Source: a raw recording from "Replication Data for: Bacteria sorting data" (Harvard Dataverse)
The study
The authors send Group A Streptococcus through a DLD device, a microfluidic pillar array that sorts particles by effective size, and film them in the array, at two outlets and in an outlet reservoir. This is device 1 of the paper.

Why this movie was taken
It is one of several short clips of passages along pillar rows, cropped by the authors to about two rows, probably in the section with the first critical diameter. Flow runs left to right. The large fixed circles are pillars; small moving objects are inferred to be bacteria or clusters. The species is non-motile, so movement is passive; whether the cells were alive is not recorded. Top: transmitted light (probably brightfield), no fluorescent marker. Bottom: the same frames, lightly smoothed, with static background and pillar vibration subtracted; mid-grey is no change, dark and bright are optical contrast, and faint pillar outlines are artefacts. All 215 frames are included, from a JPEG-compressed source with fixed contrast. Objective 40X by file name; frame interval, duration, pixel size, flow rate and strain are unknown. No stimulus is recorded.

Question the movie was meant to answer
What path does an object take relative to the pillar rows, and do its shape and orientation change on the way?

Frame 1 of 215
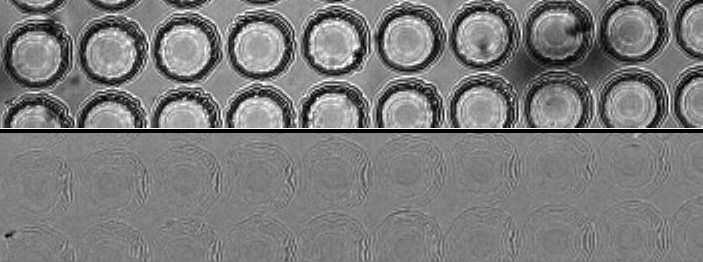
Group A Streptococcus is a non-motile coccus that divides along one axis, and its daughters often stay joined as pairs or chains. Whatever drifts through this array therefore ranges from near-spherical to elongated, and the flow alone carries it. The pillar rows run at a slight angle to the flow. In DLD devices generally, an object smaller than the critical size follows its streamline and periodically slips between pillars into the next lane (zigzag mode). A larger one has its centre pushed out of the streamlines hugging each pillar, so it stays along its row and is displaced sideways (bump mode). A chain has no single diameter. Its effective size depends on how shear and pillar contact orient it, which is what following path and orientation together can test.

At the start, one object is entering at the upstream shoulder of the first pillar in the lower row. It is compact and slightly elongated, with a dense body and a fainter extension pointing obliquely downstream, away from the pillar. This could be a short chain or small cluster, but individual cocci are not resolved. The rest of the lane holds no other clear object, so the passage should be easy to follow. One frame cannot yet show its mode.

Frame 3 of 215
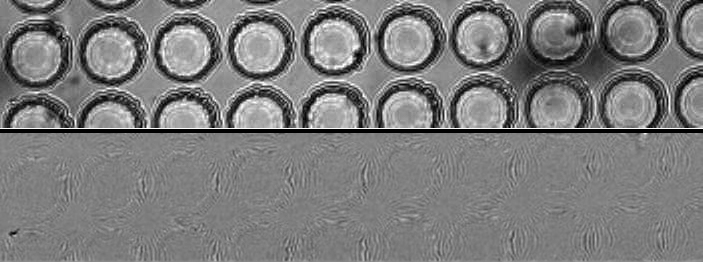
The flow is carrying the bacterial object up and around the upstream shoulder of the first lower-row pillar. Over these two steps it moves downstream by about a twentieth of the pillar spacing and slightly outward, with the pillar's curve. The object keeps its compact body and oblique extension, with the leading end still tilted into the lane. It neither tumbles nor visibly bends. A short chain or clump travelling along a curved streamline would look like this, but so would one pushed outward by touching the pillar, and contact cannot be resolved here. Its mode remains undecided until it passes the gap beyond.

A second small object, faint at the start, is moving downstream past the far shoulder of the ninth upper-row pillar, in the neighbouring lane. It goes somewhat farther in the same time, probably because it sits in faster flow. Its bright contrast may mean that it lies at a different focal height, so its size cannot be compared directly.

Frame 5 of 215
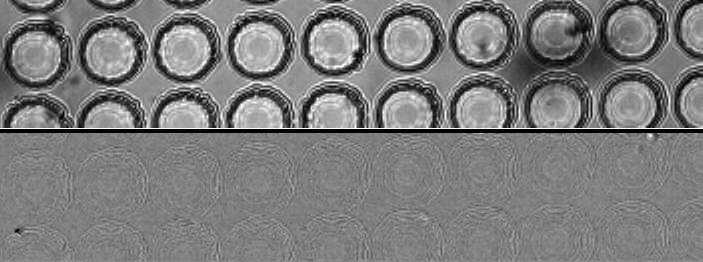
The bacterial object is still being carried around the upstream shoulder of the first lower-row pillar, but its outline has shortened. It advances by about another twentieth of the pillar spacing, at roughly its earlier pace and with only a slight outward drift. The oblique leading extension, still visible one step earlier, is now faint, leaving mostly a compact, dense body. If this is a short chain or clump, shear beside the pillar is probably rotating it, perhaps partly out of the focal plane, so that it projects a shorter length. Bending is also possible, and the pillar's refracting edge could simply hide a thin end. This weakens the earlier impression of a fixed orientation, but one step cannot establish a tumble. Its mode is still open, because it has not reached the gap beyond.

The second object, near the ninth upper-row pillar, again moves about a tenth of the spacing downstream, consistent with faster flow there.

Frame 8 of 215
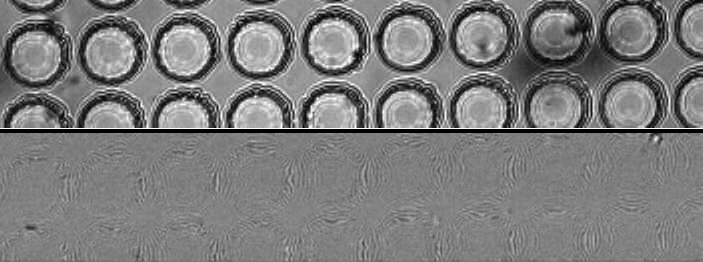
The bacterial object is now being swept toward the crest of the first lower-row pillar, where the lane is narrowest and the flow should be fastest. It advances by nearly a fifth of the pillar spacing in three steps, speeding up until its last step is about twice its earlier pace, and its path levels out. Its long axis now lies nearly along the flow and the pillar surface, with no sign of the oblique extension. A short chain turned by shear and stretched by the converging flow would align like this, and alignment presents its narrow width to the pillar. A clump shifting in focus could look similar. It has not reached the gap, so its mode is still open.

The second object slows to roughly half its pace and turns slightly toward the gap between the ninth and tenth upper-row pillars, so the faster flow noted earlier was only local. It may be starting a zigzag crossing, or simply following the streamlines' dip behind the pillar.

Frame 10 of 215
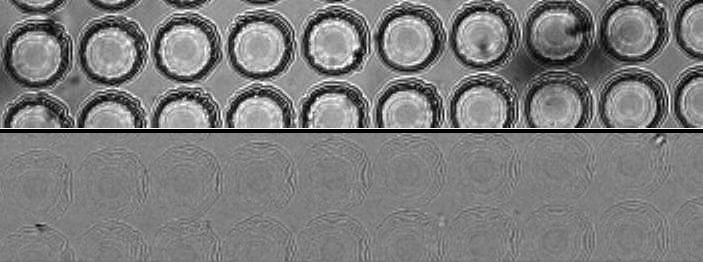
The flow carries the bacterial object across the crest of the first lower-row pillar and onto its downstream side. It covers about an eighth of the pillar spacing in two steps, more in the second than the first, and stays close to the pillar. Its body first looks more compact, then wedge-shaped, with a thin end tilting downstream and toward the pillar. That end pointed away from the pillar at the start and along the flow just before the crest. A short chain turning with the curved streamline, helped by wall shear of the same sense, would give this sequence, though refraction at the pillar edge could distort the outline. The gap that decides its mode now lies directly ahead.

The second object creeps around the downstream shoulder of the ninth upper-row pillar, which does not yet show a crossing. Two faint specks beside the gaps after the sixth and seventh lower-row pillars also drift downstream, possibly out-of-focus bacteria.

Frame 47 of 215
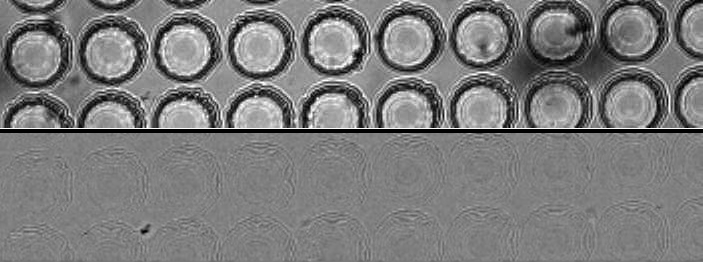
The flow has carried the same bacterial object past the first gap and over the second lower-row pillar, and it now drifts across the mouth of the second gap, still in its lane. It can be followed without a break across the interval. Staying in lane suits bump mode, but a zigzagging object can also pass several gaps before crossing, so one completed gap does not settle it.

The object makes one half-turn between the first crest and the second, and has begun another. Past this second crest, a wedge with its thin end tilted toward the pillar becomes compact and upright, then oblique, with its leading end pointing into the lane. Shear beside the row, with faster flow farther out, would rotate a short chain or clump this way. This strengthens the tumbling reading over a fixed orientation, although refocusing or bending could add to the change. The object slows to about half its crest pace as the lane widens.

The second object passes its gap without crossing: it dips slightly into the mouth behind the ninth upper-row pillar, then climbs toward the tenth pillar's upstream side and leaves the view by about frame 28. The earlier dip was therefore not the start of a zigzag step. Faint specks also drift downstream along the lower row.

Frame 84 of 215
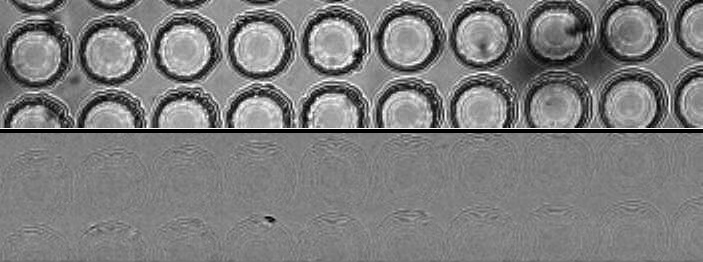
The flow has carried the bacterial object along the same row past two more gaps, and it now rounds the crest of the fourth lower-row pillar. It has taken no gap, and at each crest its centre has risen with the row, passing about midway between the pillars above and below. This suits bump mode, but does not yet prove it: the row climbs only about one twenty-fourth of a spacing per pillar, so if flow is horizontal, a zigzagging object would cross only about once in 24 pillars.

Its turning repeats. The object approaches with its leading end pointing into the lane, lies along the flow at the crest, then dips that end toward the pillar, while its pace more than doubles from gap to crest. Taken with the earlier turns, this gives about one half-turn per pillar, probably driven by shear beside the row. A fairly stiff short chain would do this, though chain structure remains unresolved.

A paler, elongated object that entered about frame 60 is at the second lower-row pillar, with a fainter one just ahead of it. Both are probably chains or clumps out of focus, and both have passed the first gap without crossing.

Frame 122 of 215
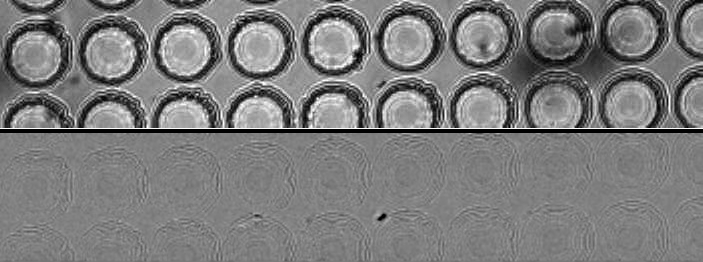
The flow has carried the bacterial object past the gap beyond the fifth lower-row pillar and onto the upstream shoulder of the sixth, still in its lane. It passes the gap's mouth at nearly constant height, with no turn into it. This again suits bump mode, but the uninterrupted run is still short compared with the roughly 24 pillars a zigzagging object might pass.

Beside this gap the object stands upright across the lane, then swings over until its outer end leads obliquely downstream. Its length stays roughly constant, about twice its width, and a faint waist shows two joined lobes, so a stiff pair, short chain or joined clump is probably turning in plane. This makes refocusing or bending less likely as the main explanation here. The outer end sits in faster flow than the end near the pillar row, which explains the direction of rotation.

The paler follower has reached the fourth crest, also keeping to the row, and its average pace is about 45% above the leader's. Around the third pillar it overtakes the fainter object ahead of it, passing on the lane side while that one sits nearer the pillars. Their changing relative position makes a single, tilting outline, so a turn of the follower itself cannot be read here. Faster flow at another channel height, or farther from the row, could explain its lead.

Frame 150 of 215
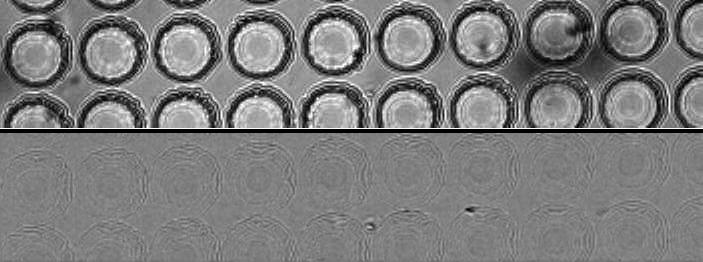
The flow has carried the bacterial object past the gap beyond the sixth lower-row pillar and onto the upstream shoulder of the seventh, still in its lane and at its earlier average pace. Another gap passed without entry again fits bump mode, but the run remains too short to exclude a later crossing by itself.

The object shows two unequal, connected lobes, supporting joined cocci or a short clump. Its smaller outer lobe swings from steeply across the lane to nearly along the flow, while its pace roughly doubles toward the crest. This repeats the turn at earlier pillars; the lobes stay together, with no clear bending.

The follower has gained more than a third of a spacing, and it separates from the fainter object it overtook. That slower one sinks deeper into the mouth of the fourth gap, then climbs out along the fifth pillar without crossing. The follower rounds the fifth pillar and dips slightly deeper into the next gap's mouth than the leader did there, yet it has levelled off, so crossing is not established. Its compact, bright-centred outline could mean a focal shift or end-on turning.

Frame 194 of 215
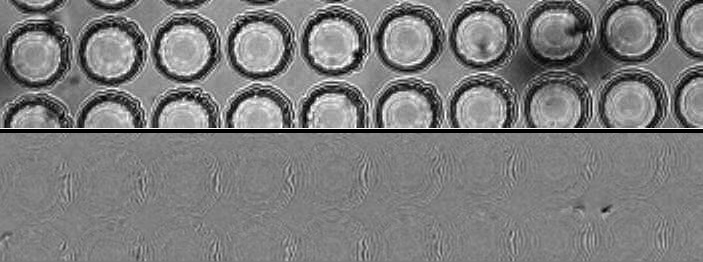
The flow has carried the bacterial object past two more gaps, beyond the seventh and eighth lower-row pillars, and onto the upstream shoulder of the ninth. That makes eight gaps without a crossing, about a third of the estimated zigzag repeat. An object simply following its streamline should by now have sunk through about a third of the lane's flow, if flow is horizontal; this one instead crosses the eighth crest still about midway between the two rows, which strengthens bump mode. At the latest gap the object dips slightly, then rises as it approaches the ninth pillar. Meanwhile it turns from compact and steep to longer and oblique, its outer end leading. Its contrast briefly inverts around the seventh gap, so shape cannot be read there, but the compact body re-emerges in one piece and the rotation persists.

The pale follower has closed to about a third of a spacing behind. It left the fifth gap's mouth without crossing, kept to the row, and gained about one spacing over this interval, perhaps in faster flow at another height or farther from the row. Part of the gain is local: it has swept over the eighth crest while the leader moves slowly through the wider region. The slower object it overtook travels well behind. Another faint object is entering at the first pillar.

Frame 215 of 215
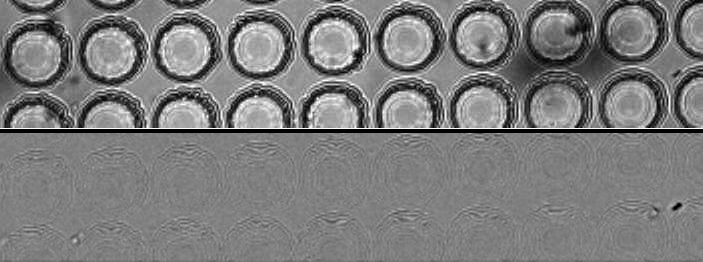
The flow carries the bacterial object past its ninth gap and onto the upstream shoulder of the tenth lower-row pillar, still beside its row. From the first crest to the ninth it has climbed about a third of a spacing, as much as the row itself, and its distance from the row at each crest has hardly changed. A zigzagging object should have drifted steadily toward the lower pillars over that run, if flow is horizontal, so bump mode is now strongly favoured, although a full repeat was not seen.

Around this gap it again swings from upright across the lane to oblique, outer end leading, nearly repeating its tilt one pillar earlier. Its length holds and two joined lobes stay clear, which supports a stiff pair or short chain rotated by shear beside the row. Orientation changes; shape does not visibly.

The pale follower falls over half a spacing behind, then closes to under a third as the leader lingers in the gap and it sweeps the ninth crest. Its net gain is now slight, so it may have moved into slower flow close behind the leader, or been slowed by it.

The newcomer drifts deep into the mouth of the first gap without yet crossing.

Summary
Flow carries non-motile streptococci through the array, and how far their centre is kept from each pillar sets their path. Times are frame numbers because the frame interval is unknown. One dense bacterial object enters at the first lower-row pillar (frame 1), rounds its crest (8–10), passes the second crest (about 35), drifts past the mouth of the fourth gap (about 94) and reaches the tenth pillar (215). It takes about 24 frames per pillar, moving more than twice as fast at the narrow crests as beside the gaps.

The object climbs with its row and enters none of nine gaps. It stands up beside each gap, swings its outer end downstream, lies along the flow near the crest, then dips its leading end. Shear beside the row probably drives this turning. Two joined lobes become clear by about 113, suggesting a stiff pair, short chain or clump. A second object in the neighbouring lane passes its gap without crossing (10–28). A pale follower enters about frame 60, overtakes a fainter object (about 100–110) and closes on the leader; one newcomer enters the first gap's mouth at the end.

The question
The movie largely answers this. The main object stays beside its row past nine gaps, and its centre passes all nine crests about midway between the rows, with no steady drift larger than about a sixtieth of a spacing. Over eight pillars it climbs about a third of a spacing, as the row does. The row climbs about one twenty-fourth of a spacing per pillar, so if flow is horizontal, a streamline-following object would have sunk through about a third of the lane's flow. Bump mode is therefore strongly favoured, in line with the authors' label "displaced", though flow direction was not measured and no full repeat of 24 pillars was seen.

Orientation changes at every pillar by almost exactly half a turn: about eight half-turns between the first and ninth crests. Actual shape shows no clear change: length stays about twice the width at all tilts, the early shortening (5) fits rotation, and the two lobes persist. Subtle bending and rotation out of plane cannot be excluded.

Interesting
1. Turning is locked to pillar passage, so the object's effective size may vary between crest and gap: it shows its width at the crest and its length beside the gap. I am confident of the half-turn per pillar, but not that it sets the path. Faster, higher-magnification imaging of pairs and chains of known length, at several flow rates, would test it.

2. The two unequal lobes stay joined through repeated shear. They could be incompletely separated daughters, cells at different division stages, or an aggregate. Joining is likely; its cause is a guess. Membrane and septum staining, with mild sonication or cell-wall hydrolase treatment, would distinguish these.

3. Objects in the same lane travel at different speeds. The pale follower moves about 45% faster than the leader between frames 84 and 194, and its lag shrinks from 2.4 spacings to a third. The object it overtakes is slower and sits deeper in the fourth gap's mouth (about 131–142), yet neither is seen to cross. Different heights in the channel, or different distances from the row, could explain this; my confidence in the cause is low. Three-dimensional tracking over more than 24 pillars would test it.

